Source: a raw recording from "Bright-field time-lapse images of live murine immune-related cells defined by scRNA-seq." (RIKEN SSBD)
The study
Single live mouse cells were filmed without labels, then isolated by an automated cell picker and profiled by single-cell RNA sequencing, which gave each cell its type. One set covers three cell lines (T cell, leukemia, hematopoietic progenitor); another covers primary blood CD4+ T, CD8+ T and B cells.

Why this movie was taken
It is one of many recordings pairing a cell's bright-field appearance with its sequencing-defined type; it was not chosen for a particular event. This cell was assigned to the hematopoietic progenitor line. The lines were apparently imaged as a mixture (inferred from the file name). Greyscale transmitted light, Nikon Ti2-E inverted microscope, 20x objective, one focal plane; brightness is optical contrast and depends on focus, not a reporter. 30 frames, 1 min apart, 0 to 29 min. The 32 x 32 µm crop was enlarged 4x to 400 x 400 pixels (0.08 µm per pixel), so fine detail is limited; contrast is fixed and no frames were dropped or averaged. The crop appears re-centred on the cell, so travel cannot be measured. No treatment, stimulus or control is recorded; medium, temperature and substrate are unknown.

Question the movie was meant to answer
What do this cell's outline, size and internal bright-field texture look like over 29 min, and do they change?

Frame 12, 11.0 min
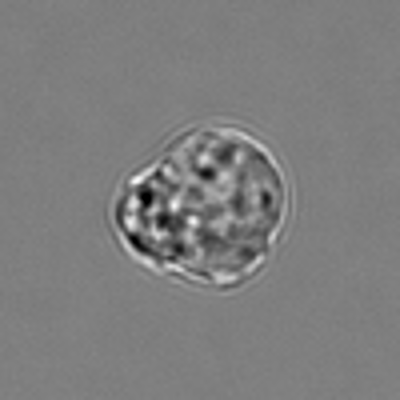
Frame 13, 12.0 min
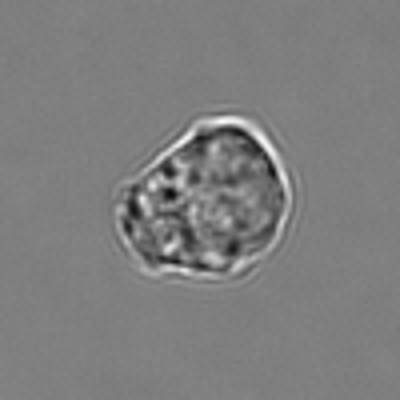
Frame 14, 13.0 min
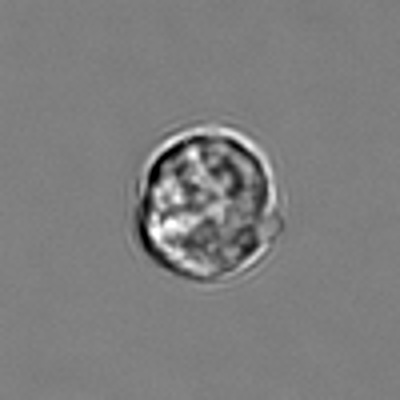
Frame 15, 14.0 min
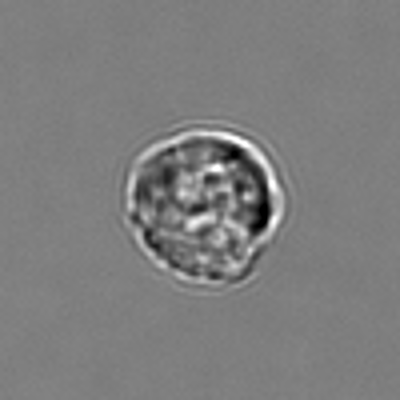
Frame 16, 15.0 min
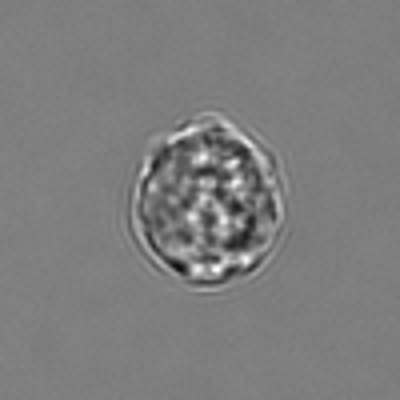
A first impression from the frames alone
A tapered, cornered cell collapses to a compact round form within one sampling interval and does not return to its former elongation. Seen: at 12 min the progenitor has a narrow left end, a nearly straight upper left flank and a flat base between corners. At 13 min it is nearly circular and visibly smaller, with a clear bulge about 2 µm across on the lower right. Area partly recovers at 14 min, but the cell stays rounder to the end. Inference: straight edges meeting at corners could mean the cell was held at attachment points, so a sudden release would round it. A burst of cortical tension would do the same, and the clear bulge would then be a pressure-driven bleb. The lasting switch, more than the rounding itself, is unexplained. Rolling to an end-on view could explain the single-frame drop, but less easily the lasting rounder shape.

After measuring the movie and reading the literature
Blood progenitor cell abruptly becomes smaller and rounder
In one of one cell, between 12 and 13 minutes, a mouse blood-progenitor cell lost its tapered end and its outline became about a sixth smaller and rounder; it stayed mostly but not entirely rounder, and similar losses of elongation occur in other films of the set.

In one of one cell, the change is real in the images. From 12 to 13 min the outline falls from 141 to 118 µm² and aspect ratio from 1.23 to 1.08. Frame 14 is 14-16% below the earlier mean at four thresholds, and a clear bulge is visible. No other usable film has so large a one-minute area drop (0 of 4).

What cannot be tested comes first. Height, substrate contact and cortical tension are invisible here, so cause is inference. Permanence came out against the claim: the cell starts round (1.04), and its last two frames reach 1.18 and 1.145, touching the earlier range. Sustained falls in elongation of similar size occur in two of four other films, both of the same line, and a larger sustained area fall occurs in a third film. One same-line cell rounds from about 1.4 to 1.03 and later reaches 1.48. The lasting switch is therefore weakly supported: p is about 0.04 for aspect ratio on a selected event.

Two fixed anchors fit poorly because the pointed end moved about 100° round the cell beforehand. I first read that as steady turning; the step test does not support steadiness (p=0.11), and another film shows an equally straight run. A single pivot remains possible.

Size gives the best clue. A cigar-shaped body rounding at constant volume should widen, and this one did not. Predictions are 132 µm² for rounding and 116 µm² for an end-on view; 118 was seen, and frame 14 lies nearer the end-on value at every threshold. Later frames (129 µm²) lie near the rounding value. The shape model is assumed. The rim is most one-sided in frame 14, but rim asymmetry does not track area within either epoch, so it is not independent evidence of tilt.

Could imaging have produced it? Partly. One focal plane projects a 3D cell, re-centring hides travel, and blur can remove 8-13% of area. But blur makes frame 13 more elongated, not rounder, and the tapered end is visibly gone. True defocus was not simulated.

I favour tail withdrawal with height gain or tilt (45%) over pure turning (25%), a contractile burst (15%), release from attachment (10%) or artefact (5%).

The record does not describe the event and no source paper was found. The nearest paper, PMC13617278, describes progenitors that attach, detach and appear round or elongated. What remains new is one measured step in one cell: a modest example of familiar amoeboid behaviour.

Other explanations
1. Pure turning toward an end-on view, about 25%. For: frame 14 area near the end-on prediction at four thresholds, minor axis not widened. Against: roundness mostly persists for 16 frames while the outline keeps changing. Turning could not be tested from texture.
2. Burst of cortical tension with a pressure-driven bleb, about 15%. For: compact outline and clear bulge in the same frame. Against: by eye, bulges also occur earlier (frames 8, 11); no tension readout. It could also cause the tail withdrawal.
3. Sudden release from attachment points, about 10%. For: straight edges and corners; a spread cell that lets go also becomes taller and smaller in outline. Against: the pointed end moved about 100° before the event, so two fixed anchors do not fit; a single contact acting as pivot is not excluded. That corners change place is by eye only.
4. Focus or segmentation artefact for the whole event, about 5%. For: blur or lower contrast can remove 6-13% of area and the rim changed. Against: blur raises AR, contrast in frame 14 was higher, the tapered end is visibly gone. True defocus was not simulated.
Chance: the persistence may be one dwell of an ongoing fluctuation under any of these; equal sustained AR falls occur in 2 of 4 other movies.

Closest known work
Nearest: PMC13617278 (passages read). Human cord-blood CD34+ progenitors on fibronectin attach, detach and migrate, are round or elongated, and the authors infer rapid interchange between forms. Same: progenitor, both forms, dynamic attachment. Differs: human primary cells on fibronectin; their elongated class is AR 2 or more, so this whole movie would count as round. Left as new: only the measured size of one such step in one mouse progenitor-line cell.
PMC10165398 (passages read): partial loss of adhesion makes interphase HeLa cells reduce area and aspect ratio by actomyosin contraction. Differs: spread cells, enzyme-induced, about 15 min.
PMC4328143 (passages read): contractility switches zebrafish progenitors from blebbing to a polarised form, reversible on diluting LPA. Differs: fish cells, LPA.
PMC9090490 (passages read): T cells in collagen have run and stop modes separating at about 150 s, run cells longer and thinner. Differs: T cells, 3D matrix and imaging.
PMC2808253 (passages read): T cells with microtubules disrupted lose a stable uropod, bleb and turn often; ROCK inhibition restores polarity. Same: unstable rear, blebs, turning. Differs: human T cells, drug.
PMC2794375 (passages read): flotillins at the uropod in blood cells including progenitors. Differs: no shape time course in the passages read.

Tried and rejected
Texture rotation to measure rolling: correlations 0.14-0.34 with inconsistent angles, so neither supports nor excludes rolling. Shuffle test for the change point: too liberal for autocorrelated AR; AR(1) null used. Steady rotation of the tapered end as evidence: withdrawn, step test p=0.11 and equal run in other3; only its net displacement is kept. Area-rim correlation as evidence of tilt: withdrawn, absent within epochs. Third-moment tail direction: noisy after frame 14. other2 frame 23 excluded, debris joined to the mask. Leukemia movie not used, merged with a neighbour.

